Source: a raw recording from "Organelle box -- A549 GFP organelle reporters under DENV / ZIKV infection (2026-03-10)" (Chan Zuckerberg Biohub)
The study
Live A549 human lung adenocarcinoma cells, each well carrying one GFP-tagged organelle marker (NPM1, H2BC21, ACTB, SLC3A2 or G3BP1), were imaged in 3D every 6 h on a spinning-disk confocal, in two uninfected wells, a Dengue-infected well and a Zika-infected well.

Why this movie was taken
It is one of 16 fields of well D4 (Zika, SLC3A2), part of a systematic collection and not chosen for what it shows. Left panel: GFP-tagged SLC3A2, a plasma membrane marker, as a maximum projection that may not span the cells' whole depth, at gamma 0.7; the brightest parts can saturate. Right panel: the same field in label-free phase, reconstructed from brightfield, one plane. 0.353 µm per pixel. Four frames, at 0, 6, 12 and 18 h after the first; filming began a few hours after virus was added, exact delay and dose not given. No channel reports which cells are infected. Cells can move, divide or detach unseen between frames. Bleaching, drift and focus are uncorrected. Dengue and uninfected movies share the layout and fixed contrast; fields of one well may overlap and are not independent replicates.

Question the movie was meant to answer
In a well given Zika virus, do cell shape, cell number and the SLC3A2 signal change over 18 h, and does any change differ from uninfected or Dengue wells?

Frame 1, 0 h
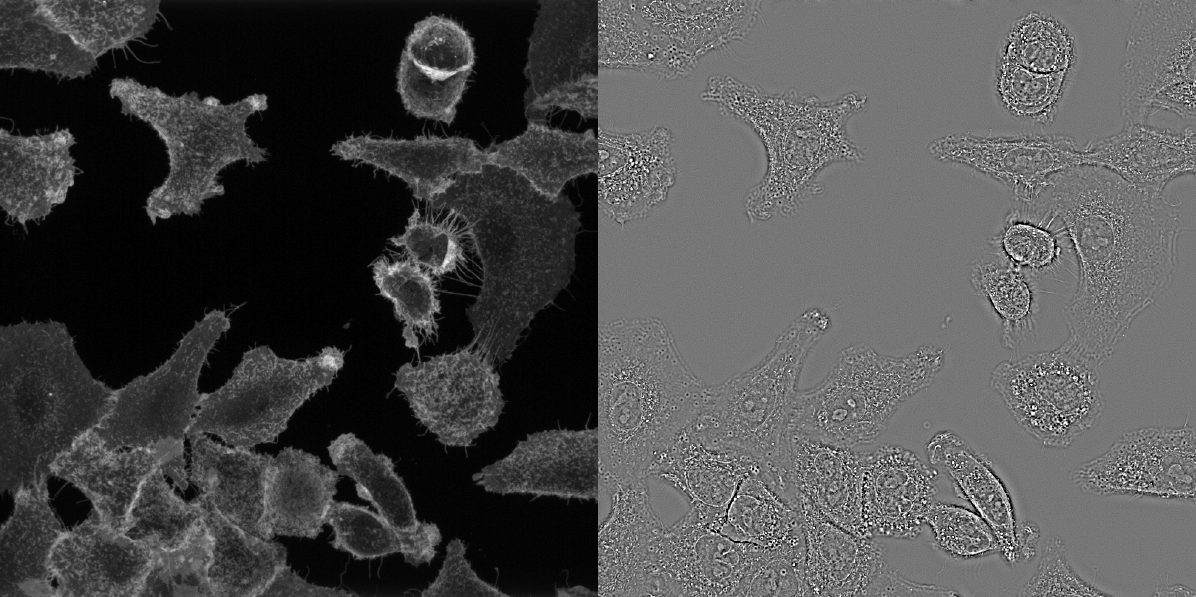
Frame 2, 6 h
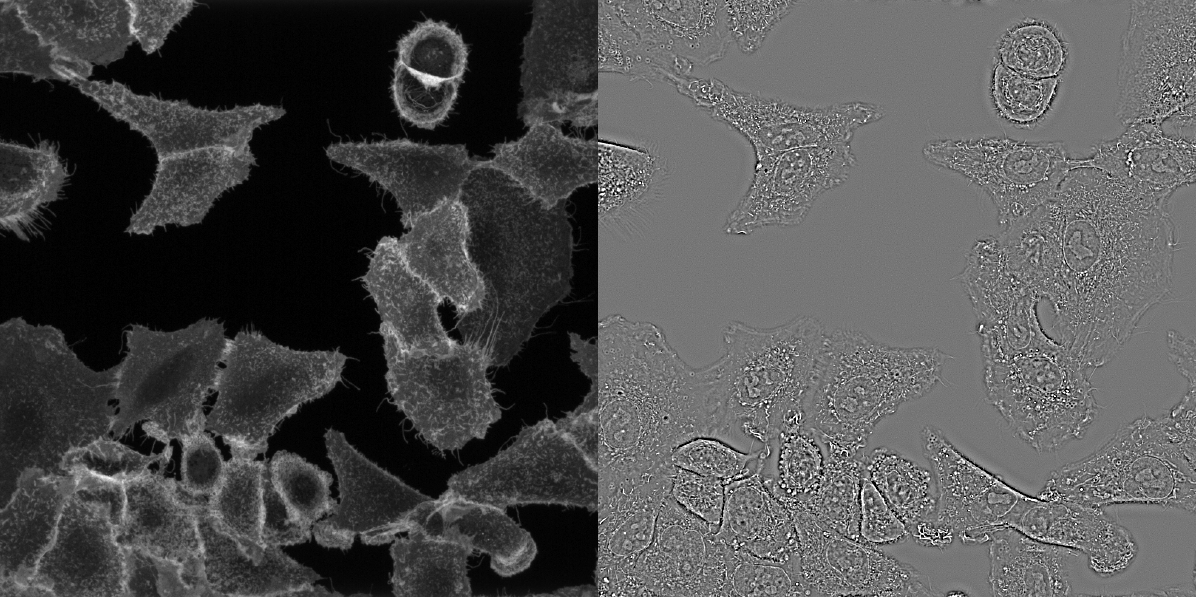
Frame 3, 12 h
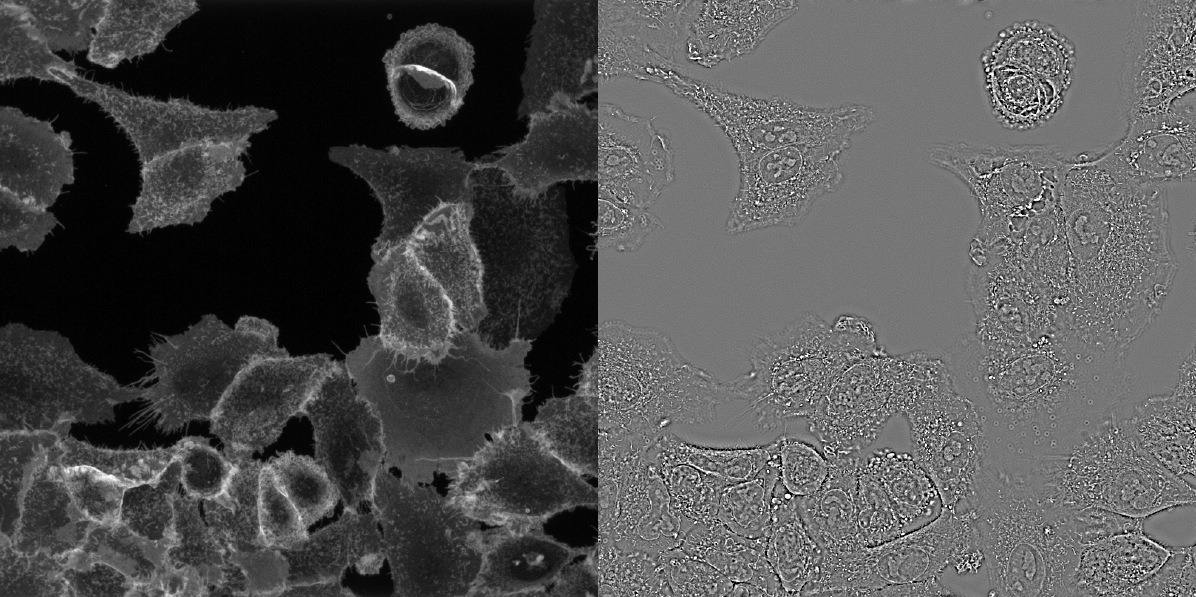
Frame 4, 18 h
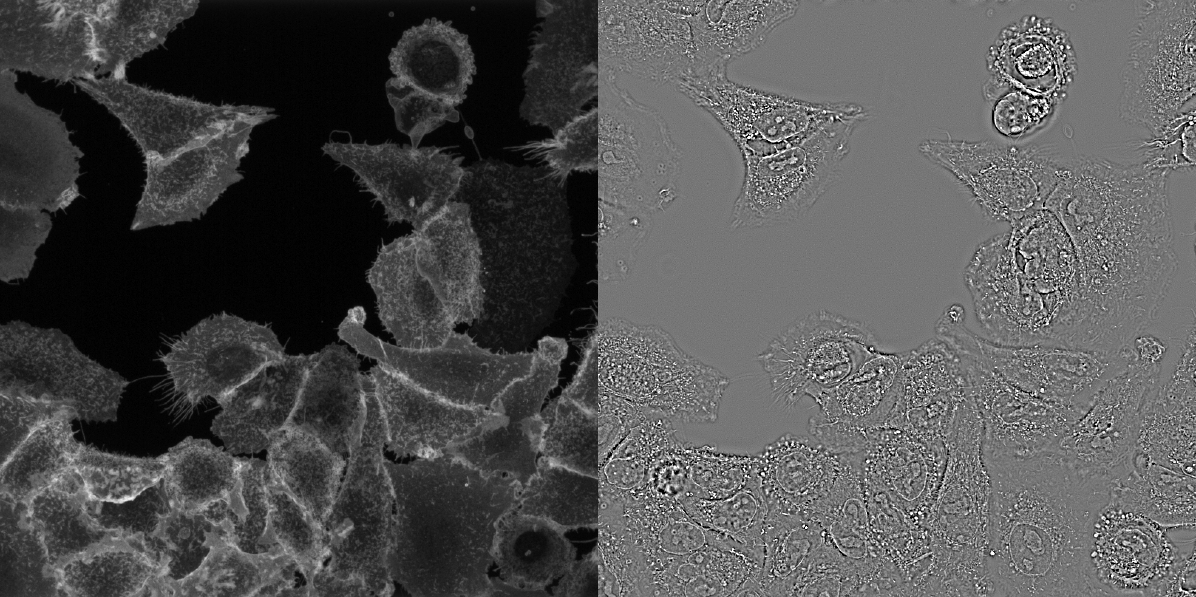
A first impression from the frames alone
A rounded pair stays unspread for 18 h as its contact curves into a cap, ending with a compact body inside a clear space. Seen: the two cells share a bright, nearly flat SLC3A2 interface at 0 and 6 h. At 12 h the interface arches over the lower cell inside a nearly common outline, and in phase that cell's contents have drawn in. At 18 h the upper cell is blebbed and holds a compact granular body in a clear space. Established: daughters usually respread within hours, and entosis favours poorly adherent, contracting pairs. Inference: the sequence flat contact, cap, then inner body is the order expected if one cell invades the other, but early death of either cell gives similar images. A blebbed rounded pair also occurs in the Dengue field, so Zika specificity is not supported.

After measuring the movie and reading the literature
Rounded pair: no cell found inside the other
Two cells stuck together stayed round for 18 hours; the wall between them bulged first one way and then the other, and at the end a shrunken remnant lay beside a swollen, blebbing cell, with no outer membrane found around the body inside that cell.

The decisive tests, z-sections with DNA and death dyes, cannot be run on these files, so what follows is the best reading of one pair in four frames.

Two rounded A549 cells in a Zika-well field stay attached and unspread in 4 of 4 frames. The first reader described a flat contact that becomes a cap and then a body in a clear space, and suggested one cell invading the other. The rounding and the late inner body are real, but the contact was not flat. It bulged 5 µm into the lower cell at 0 and 6 h and 3.6 µm into the upper at 12 h. The maximum projection can turn tilt or rotation into curvature, so this reversal is not a measurement of pressure.

At 18 h a collapsed remnant lies outside, where the lower cell had been. A granular body with clear spaces is in the lower cell at 12 h and in the upper at 18 h; each is about the size of the cell's own nuclear region, 12 µm. A swallowed cell should carry an SLC3A2 shell. None was found at 18 h: 0 of 24 rays, against 20 to 24 of 24 in four known closed membranes. A fifth control gave only 8 of 24, so the test can miss one, and the 12 h body could not be cleared because 14 of 24 rays met signal near the window edge.

One measurement goes the other way. The upper outline grew 58%, from 404 to 638 µm². Swelling, flattening and blebbing would do that, but so would holding another cell. The lower cell's GFP fell from 731 to 320 between 12 and 18 h, and the upper's from 738 to 561 over the movie, while the field was steady.

I favour two poorly attached cells degenerating side by side, the lower first (about 70%), over completed entosis (9%), failed invasion (11%) or a full projection and focus effect (10%). Collapse of one cell is seen; death of the upper cell, sister origin and the remnant's identity are inferred. Cause is untested.

The full sequence repeats in 0 of 5 other movies. A long-lived rounded pair appears in one Dengue field and in 0 of 2 uninfected fields, too few to compare. In this field another rounded pair spread by 6 h.

The nearest paper opened, PMC5850402, already shows shape-scored death of Zika-infected A549 cells; PMC7349056 found wild-type confluency unaffected. What remains is one descriptive case of contact reversal before collapse.

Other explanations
1. Completed entosis at 18 h (about 9%). For: long rounding, blebbing, body in a clear space, upper outline +58%. Against: remnant outside at the lower cell's place; 0/24 shell rays; matching size to the own nucleus. It needs the remnant to be other debris and the inner cell to have lost SLC3A2.
2. Partial invasion by the lower cell at 12 h, then release or failure (about 11%). For: +3.6 µm upward bulge under a nearly common outline; release of inner cells is reported (PMC9102690). Against: lower cell still forms about half the outline (467 of 950 µm²) at 12 h and is collapsed at 18 h. Not excluded without z-sections.
3. Stacking, rotation or focus explaining curvature and inner body in full (about 10%). For: wide, tilted-looking plate; max projection; single phase plane. Against: phase shows contact, inner bodies and remnant separately.
4. Ordinary late division: 18 h without spreading is too long; another pair in this field, round at 0 h, had spread by 6 h.

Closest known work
Nearest: PMC5850402 (opened by passages). Live imaging of Zika-infected A549 cells; more than half died within 16 h of the reporter moving to the nucleus, scored by DIC shape. Same: cell line, virus, collapse seen by shape. Differs: infection known per cell; the passages read describe no pair and no contact curvature. What is left as new here is one descriptive case of contact reversal before collapse, infection unknown.
PMC7349056 (opened by passages): low-dose Zika left wild-type A549 confluency unaffected over 6 days; RIG-I-lacking cells died. Cautions against blaming the virus.
PMC5505699 (opened by passages): mitotic entosis, including one daughter entering another; real internalisation tracked, unlike here.
PMC9102690 (opened by passages): review; inner cell shrinks in an enlarging vacuole, some are released. Resembles the 18 h phase image but needs enclosure.
PMC3254656 (opened by passages): worm two-cell embryo; contact curvature tracks pressure and cortical tension. Differs: healthy embryo, no sign reversal before collapse.

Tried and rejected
Bleaching: rejected, field median steady. Straight-chord split of the two cells: biased by curvature, replaced by a split along the traced contact, which still shows the upper outline growing. First eight-ray shell test had a control of different geometry; replaced by one 24-ray test on body and controls. That test gave only 8/24 on one Dengue cell at 12 h, so its miss rate is not zero. Phase local contrast in rings did not separate body from clear space. Radial profile of the Dengue cell: uninformative. Field shift between frames up to about 9 px in the first interval; shapes were measured within frames. Searches found no direct report of entosis in flavivirus-infected or A549 cells, titles and abstracts only.

